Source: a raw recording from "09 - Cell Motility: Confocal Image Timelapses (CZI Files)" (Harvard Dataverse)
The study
Live cells carrying a constitutive red reporter were imaged hourly in hydrogels (3D culture inferred) to track motility. There are three conditions, Control, Stiff and CondMed (inferred: untreated, gel stiffening, conditioned medium), each with three gels and three fields per gel, in four sessions. Species, cell type and gel composition are not stated.

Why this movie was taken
It is one recording of this collection: Stiff, gel 2, field 1, second session, labelled hours 15-24. What hour 0 marks, and when and how stiffening was done, are unknown. Left (grey): red reporter, maximum projection of 27 confocal planes (nominal step 5.67 µm), so movement in depth is not shown directly. Right: the same signal in red over brightfield, middle plane only, used by the authors to track gel drift. 10 frames, 1 h apart, spanning 9 h; 10x/0.30; field 639 µm wide per panel. Contrast is fixed and the brightest parts saturate. Drift in xy and focus is uncorrected: motion shared by the whole field is gel or stage drift, and cells can brighten or fade by changing depth. Lack of red does not mean lack of reporter. Large round brightfield outlines are unidentified.

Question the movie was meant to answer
Do individual cells move or change shape in the gel over these hours, beyond any shared drift, and by how much?

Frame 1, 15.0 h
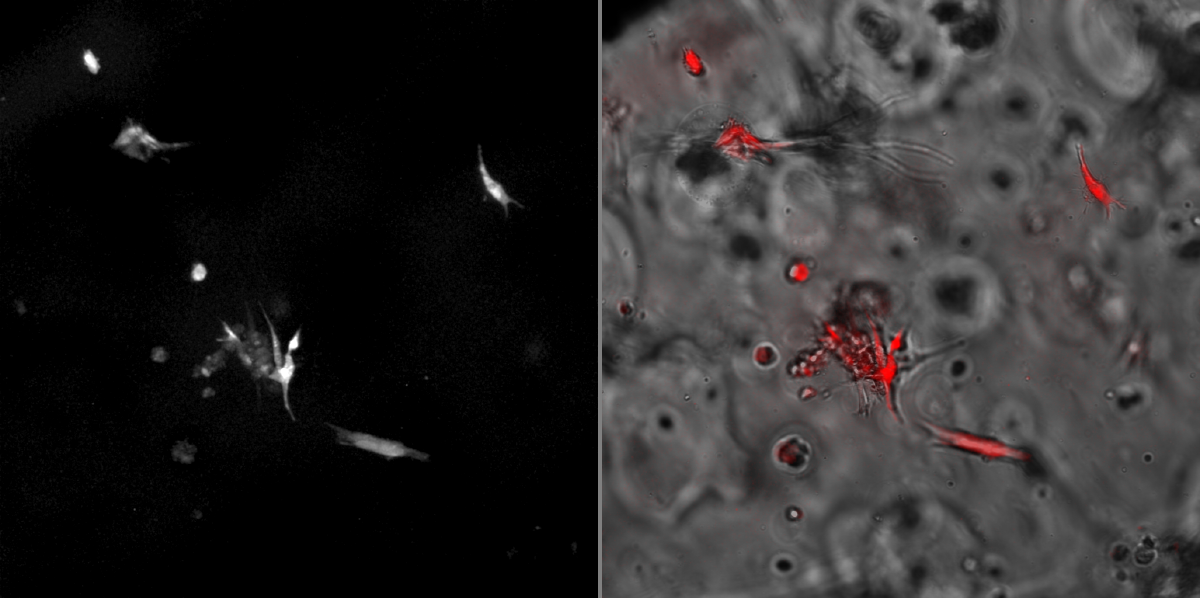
The reporter-carrying cells are spread through a hydrogel, where movement normally requires a cell to push out actin-driven protrusions, grip the matrix if it offers adhesion sites, and pull its body forward with actomyosin. In other 3D gels, a cell must also squeeze through, deform or degrade the surrounding network, so stiffening can restrain it or give it firmer traction. The movie probes how far these cells move or remodel in a stiffened gel; a single frame cannot show either.

At 15 h the population is mixed. Two isolated cells are already elongated: a spindle of roughly 110 µm near the central cluster, and a shorter cell, about 75 µm, with a long process at one end and forked tips at the other. Such polarity suggests they have found or made room to spread. Several other cells remain compact, about 15-30 µm across, and may be confined, newly divided, weakly adherent or dying. In the central cluster, a bright branched cell with long arms, a tail and a pointed body joined by a narrow neck lies against dim, granular material that could be stressed cells or debris. Some structures carry little or no detectable reporter: long branching processes beside the upper spread cell, which may be thin extensions, dimly expressing cells or tracks left in the gel, and a dark, out-of-focus body against the spindle's far end, probably another cell.

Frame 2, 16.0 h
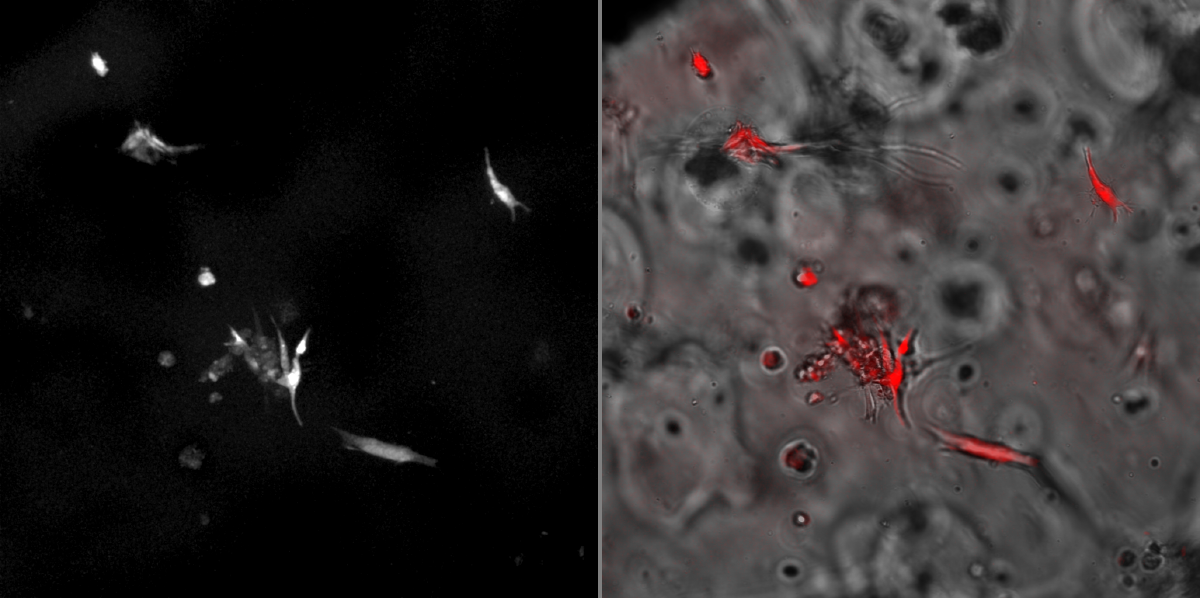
A body with no detectable reporter reshapes most this hour, while the reporter-carrying cells hold their places. Beside the spindle's far end, the dark, out-of-focus body stretches into a band about 100 µm long that points away from the spindle. A motile cell elongating along its path would look like this; the blur leaves its identity uncertain.

The reporter-carrying cells move only with the gel, which shifts by about 8.5 µm near the upper cells and 9.5 µm near the lower ones. The small difference means that the gel itself stretches slightly. The spindle keeps its length within measurement error.

Small edge changes suggest some cells are still active. The compact round cell above the cluster gains a small reporter-positive lobe, possibly a bleb pushed out by cortical contraction. In the branched cell of the cluster, reporter recedes by roughly 10 µm from the tip of one long arm even though most cells look slightly brighter, so that arm may be retracting or thinning. The forked cell's finest tips and the ragged outline of the uppermost small cell also change a little, and slight refocusing could contribute to these.

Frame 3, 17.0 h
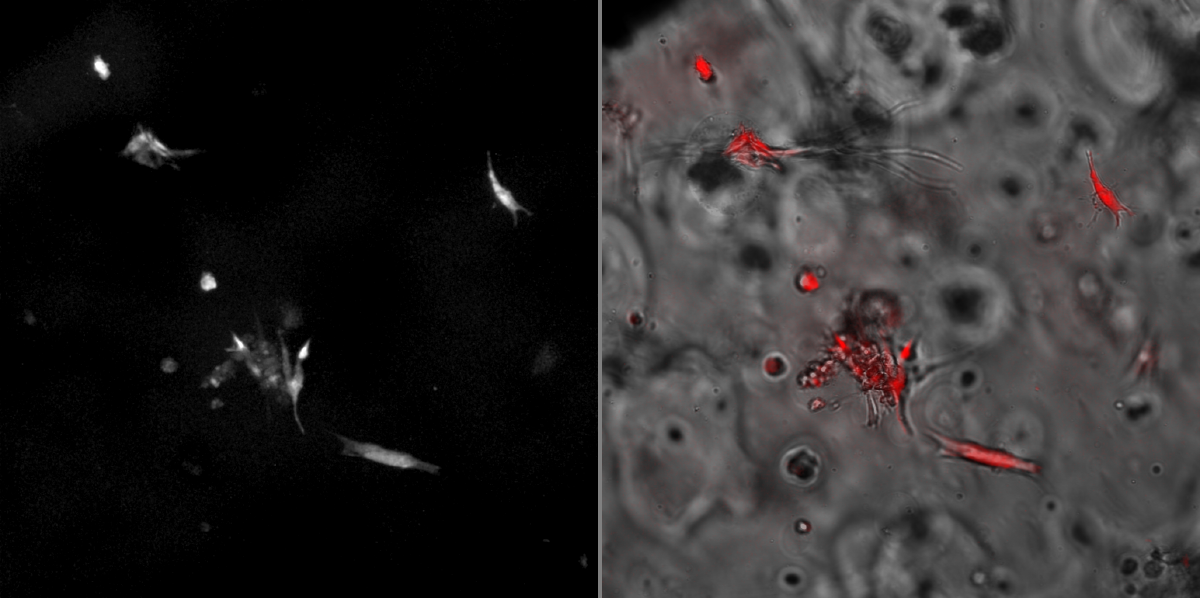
The branched cell of the cluster loses about half its reporter this hour, and a separate round cell empties almost completely. In the branched cell the body and the long tail dim together while the long arm fades, and the pointed body joined to it by a narrow neck dims less. Loss spread through one cytoplasm fits reporter leaking through a damaged membrane, with the neck slowing escape from the pointed body; withdrawal of cytoplasm could contribute. The round cell below the cluster drops by about nine tenths. Its outline stays sharp in the middle plane, so it should still lie within the projected depth, and leakage through a failing membrane is more likely than movement out of view. Death is not proven in either cell.

The dark, unlabelled body beyond the spindle gathers again after stretching. Its centre lies 45-50 µm farther along than an hour ago, far more than the 4.5-8 µm local drift, and only a faint thin line remains where it adjoined the spindle. Elongation followed by body advance, perhaps with a trailing fibre, is what a migrating cell does; this is probably one lacking visible reporter.

The spread reporter cells stay anchored, and the spindle keeps its length. The compact cell largely loses its small lobe, which supports a transient bleb.

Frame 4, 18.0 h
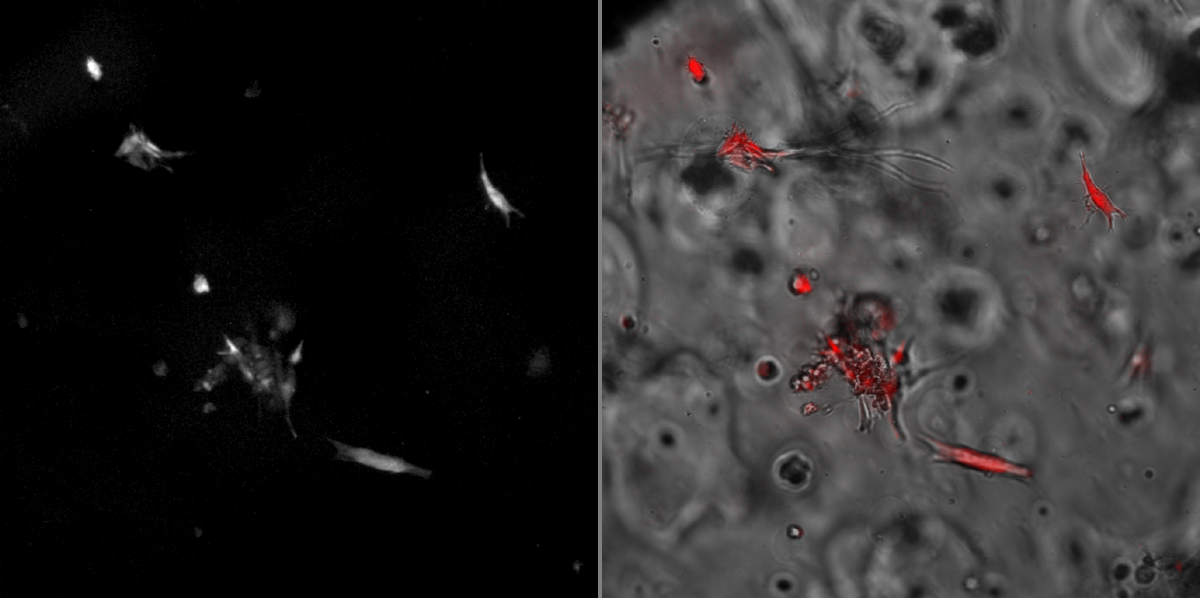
The branched cell of the cluster goes on emptying: its body loses about half of what remained, its tail dims further, its long upper arm is no longer detectable, and the pointed body joined to it now falls steeply too. The spread cells elsewhere lose only about 15 per cent, so most of this loss belongs to the cell. Continued leakage through a damaged membrane fits best, since the brightfield outlines of the tail and the pointed body stay in place. The round cell beside the cluster loses about half its reporter inside an intact, sharply focused outline, which makes a depth shift an unlikely cause there as well. The dim cell above the cluster brightens instead, perhaps because it is moving toward the imaged depth.

The dark, unlabelled body beyond the spindle advances about 16 µm relative to nearby features, slower than before and still compact, so the probable migration continues.

The spread reporter cells stay anchored while the gel moves 7-10 µm, more near the lower cells, and stretches further. Polarised shape without net travel suggests that protrusion and contraction are balanced against adhesion or confinement, though the movie does not measure forces. The branching processes near the upper cell hold their shape, which favours stable extensions or gel tracks over actively growing protrusions.

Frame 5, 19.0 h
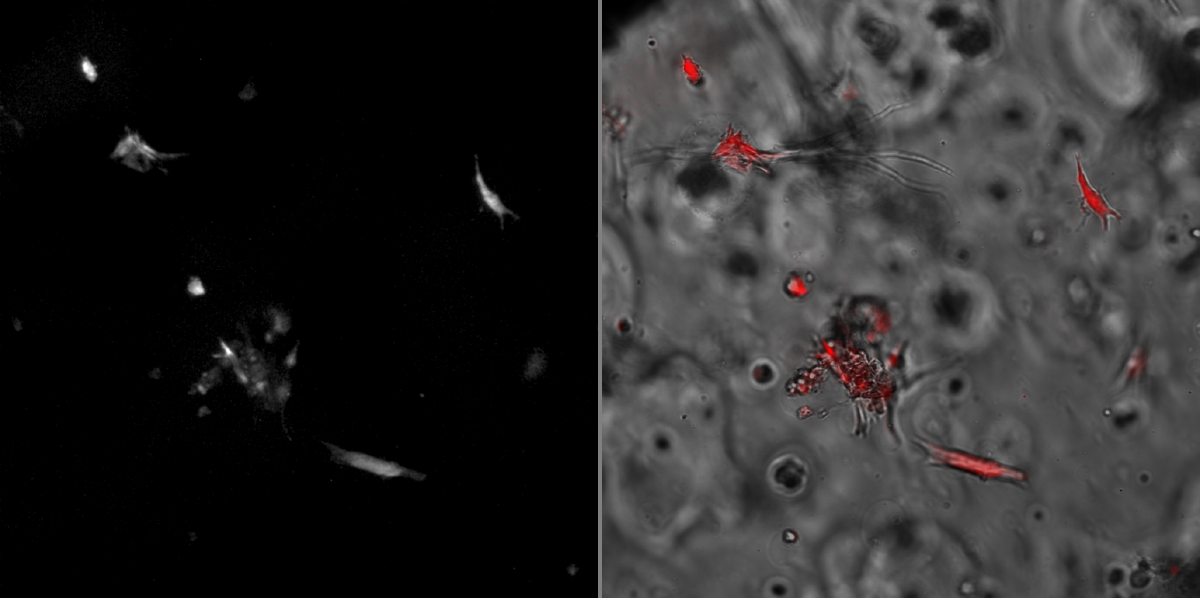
The injured cells keep emptying faster than their neighbours. The branched cell's body, its tail and the pointed body each lose close to half of their remaining reporter, while their brightfield outlines stay in place. The round cell beside the cluster loses about three quarters. The spread cells dim as well, by roughly 8-15 per cent, so a small part of every loss is shared by the whole field, through bleaching or a change in excitation or detection, and only the excess belongs to the injured cells. Loss of soluble reporter through a damaged membrane would fit that excess. The cell above the cluster again brightens against the common trend, so any depth change acts on some cells only; the emptied round cell stays sharply focused in the middle plane and should still be within the projection.

The dark, unlabelled body beyond the spindle moves on by about 14 µm but becomes blurrier, as if it were leaving the focal plane as it travels.

The reporter-carrying spread cells stay anchored through 5-7 µm of local drift. The spindle and upper spread cell keep their form, and the forked cell changes only its fine side processes. The compact round cell regrows no clear lobe, and the branching brightfield processes remain still.

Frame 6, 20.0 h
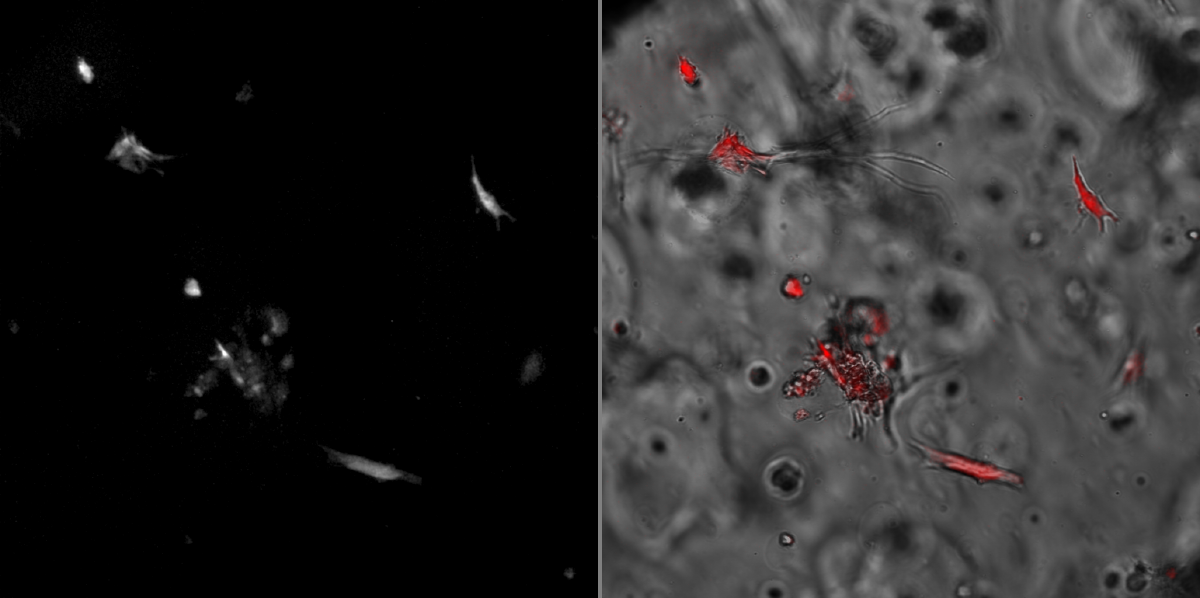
The cluster puts out a new process while its injured cells finish emptying. At its upper edge, beside the cell that has been brightening, a finger-like extension 15-20 µm long appears in brightfield where an hour ago there was only a dark base. It carries no clear reporter, so it probably belongs to a cell with little visible reporter, pushing out a protrusion toward the compact round cell.

The pointed body loses the signal from its tip, leaving a dim compact spot, yet its tip is still present in brightfield. The cell has therefore not clearly drawn in: a tip this thin holds little cytoplasm and drops below detection first as reporter drains away. The branched cell's tail loses its remaining reporter but keeps its outline, and the round cell next to the cluster is almost empty inside an intact outline. Gradual emptying over hours favours slow leakage or protein breakdown over abrupt lysis, though neither is proven.

Elsewhere the reporter cells stay anchored through 3.5-5 µm of local drift and keep their shapes. They dim slightly together again, now about a third below their 16 h level, which is a shared change and not individual loss. The dark body beyond the spindle is now too faint to follow reliably.

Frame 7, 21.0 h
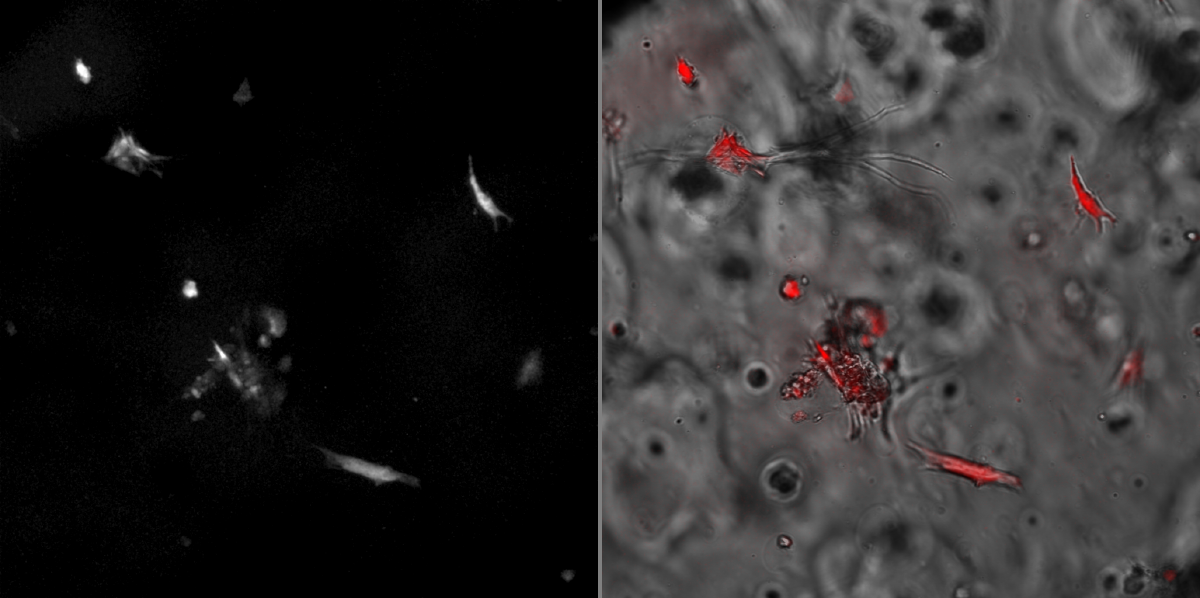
The new process at the cluster's upper edge lengthens a little, to roughly 20-25 µm, still without clear reporter, while the spread cells remain anchored. Slow extension over two hours, with its base fixed in the cluster, fits a cell probing the gel before any body travel. The spindle's thin tip facing the cluster looks longer only because dim structures have become easier to see; its brighter outline keeps its length apart from the 2-3 µm of shared drift.

Reporter in the intact spread cells rises together by about a quarter to two fifths, and a background haze returns at about its 15-17 h level. Such a common rise, following the common fall, points to excitation or detection, not to new expression, bleaching or reporter released by dying cells.

Against that rise, the branched cell, its pointed body, the tail and the round cell beside the cluster recover nothing, so their depletion is real. The cells above the cluster and near the far edge brighten about twofold, more than the shared change, probably because they are moving toward the imaged depth as the gel deforms. The forked cell and compact round cell change little.

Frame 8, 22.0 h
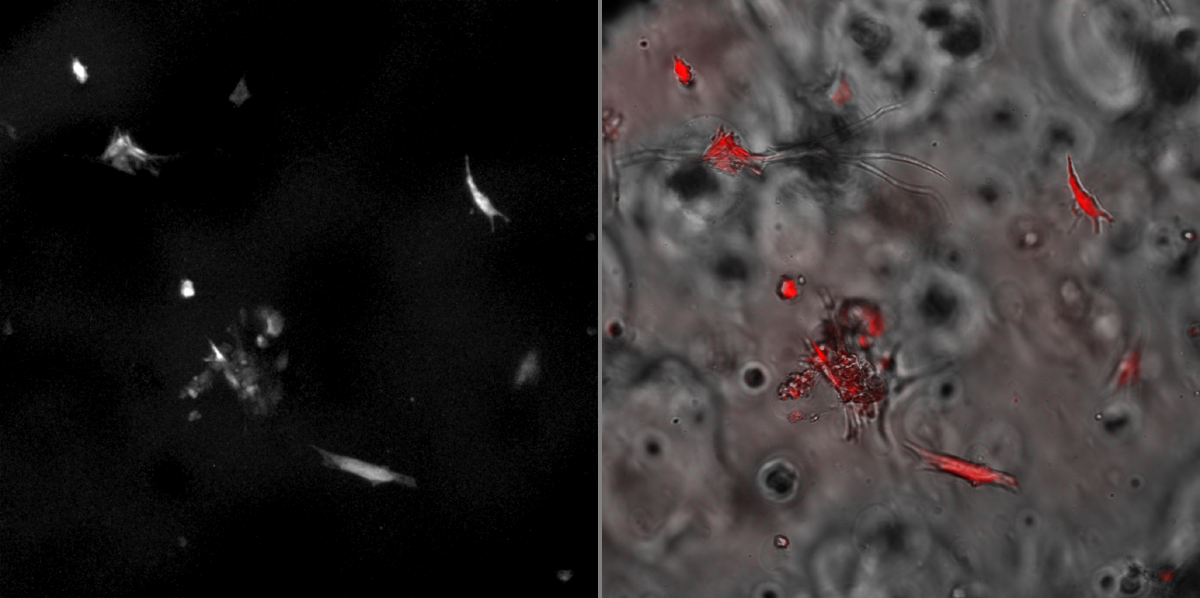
The cluster's new process extends again, to about 30 µm, as the clearest protrusive activity in the field. It has grown by several micrometres an hour for two hours and still carries no clear reporter, so reporter alone would miss it. Steady extension from a fixed base fits an actin-driven protrusion gaining purchase in the gel; whether it pulls on the matrix cannot be seen.

The spread reporter cells hold their positions through roughly 3 µm of shared drift, and both ends of the spindle follow the gel. The drift is now nearly the same everywhere, so the stretching of the gel has almost stopped. Since the cells stay put with or without that stretching, the gel appears to carry them passively.

Reporter rises in the intact cells together again and the diffuse haze strengthens, with dark zones around some out-of-focus structures, as expected from a change in excitation or detection with local shading or exclusion. The apparent few-micrometre gain at the tip of the cluster's sharp spike is no more than this brightening could reveal. The forked, compact and upper spread cells keep their forms, and the brightfield branches stay still. The round cell beside the cluster remains depleted, with its outline intact.

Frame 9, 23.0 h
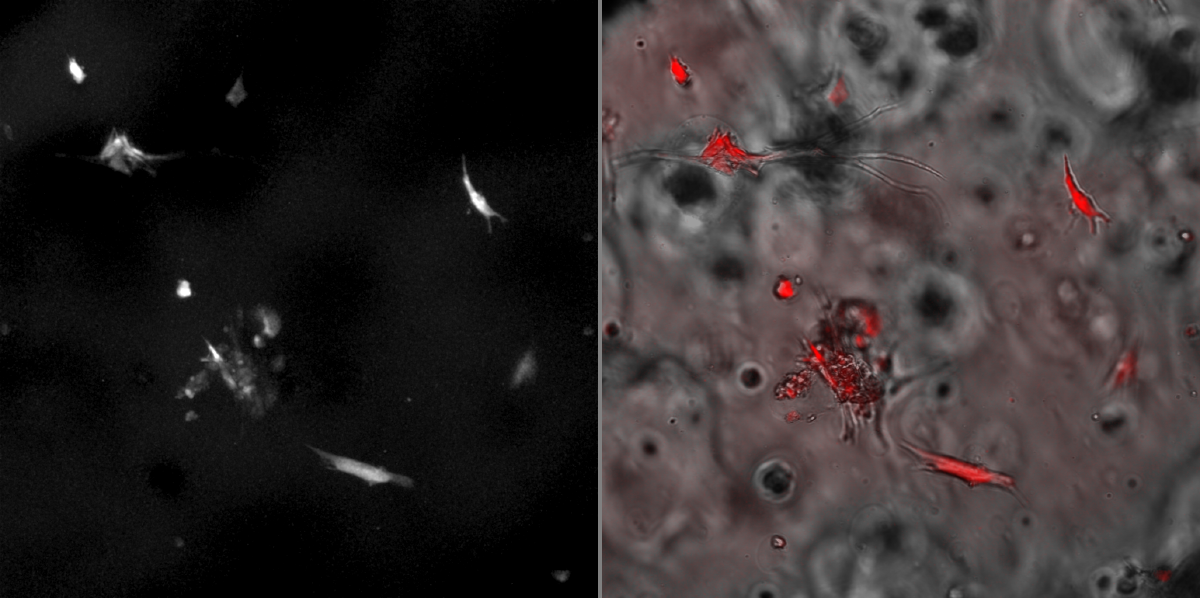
The spindle gains a thin process at its far end, and the cluster's process reaches its greatest length so far. From the spindle's blunt tip, a straight extension about 30 µm long appears in brightfield where a short stub stood an hour ago. It carries no clear reporter and lies along the line where a fainter thread was seen at 17-18 h, so it could be a new protrusion reusing a track, or an older fibre coming back into focus; the sharpness of neighbouring features changes little. At the cluster's upper edge the finger-like process extends to about 35 µm. Both are protrusions without body travel, and reporter alone would miss them.

The upper spread cell's processes are now best read as thin cell extensions, at least near the body. Reporter becomes traceable along the arm on one side, and on the branching side it again reaches as far as at 15-16 h. The shared brightening explains why it shows now; the brightfield arms were already there and keep their shape, so this is not new outgrowth. A dark, out-of-focus body inside the round outline beside this cell becomes rounder, perhaps a cell drawing in.

The reporter cells stay anchored through about 3 µm of shared drift. The forked cell keeps its form, and the compact cell stays round.

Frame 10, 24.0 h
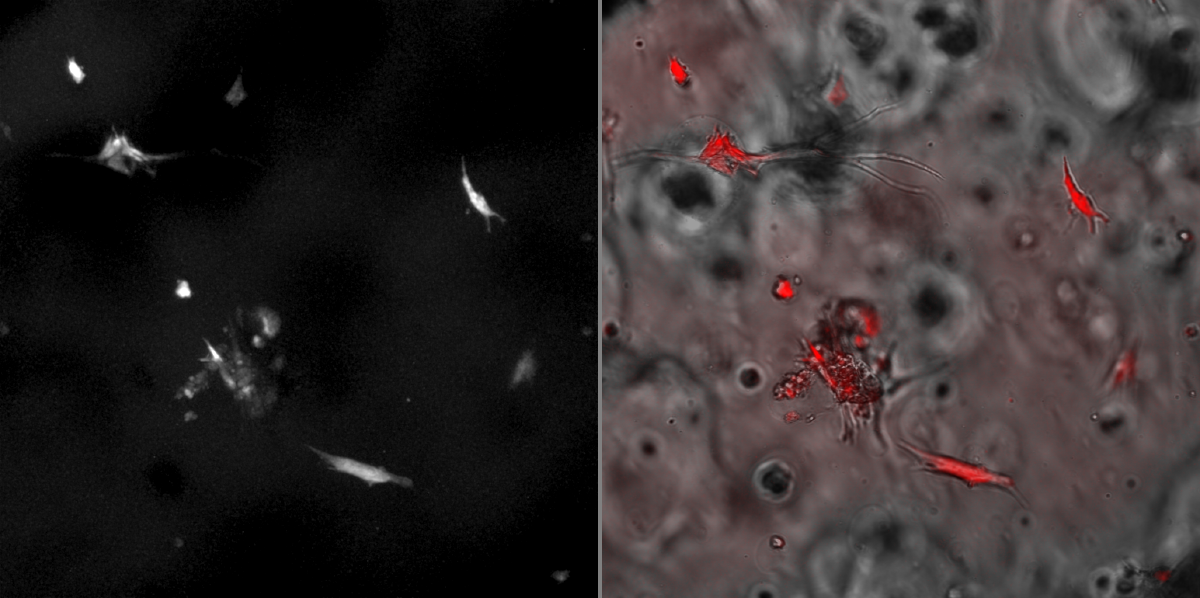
The cluster's finger-like process withdraws this hour: about 35 µm long at 23 h, it is back to a short base, while neighbouring structures keep their focus. Extension over hours and collapse within one suggests a protrusion that failed to hold the gel and was pulled back by actomyosin, though a tilt out of the focal plane could mimic this. The spindle's thin far-end process persists at 30-35 µm, so it is a better candidate for a stable extension.

The spread reporter cells finish the recording anchored, with about 1 µm of shared drift. The upper cell's reporter remains traceable along both arms, which supports reading them as cell extensions near the body; the far branches still lack clear signal and stay still. The dark body inside the round outline beside it stays rounded and shifts slightly away from the cell.

Across nine hours, the intact reporter cells moved mainly with a drifting, stretching gel. The branched cell and two round cells lost their reporter, probably through membrane damage. Thin processes came and went without carrying reporter cells forward, and the only likely migration was of a body without visible reporter, between 15 and 19 h. Polarity without travel suits firm adhesion or confinement; this one gel cannot show whether stiffening is the cause.

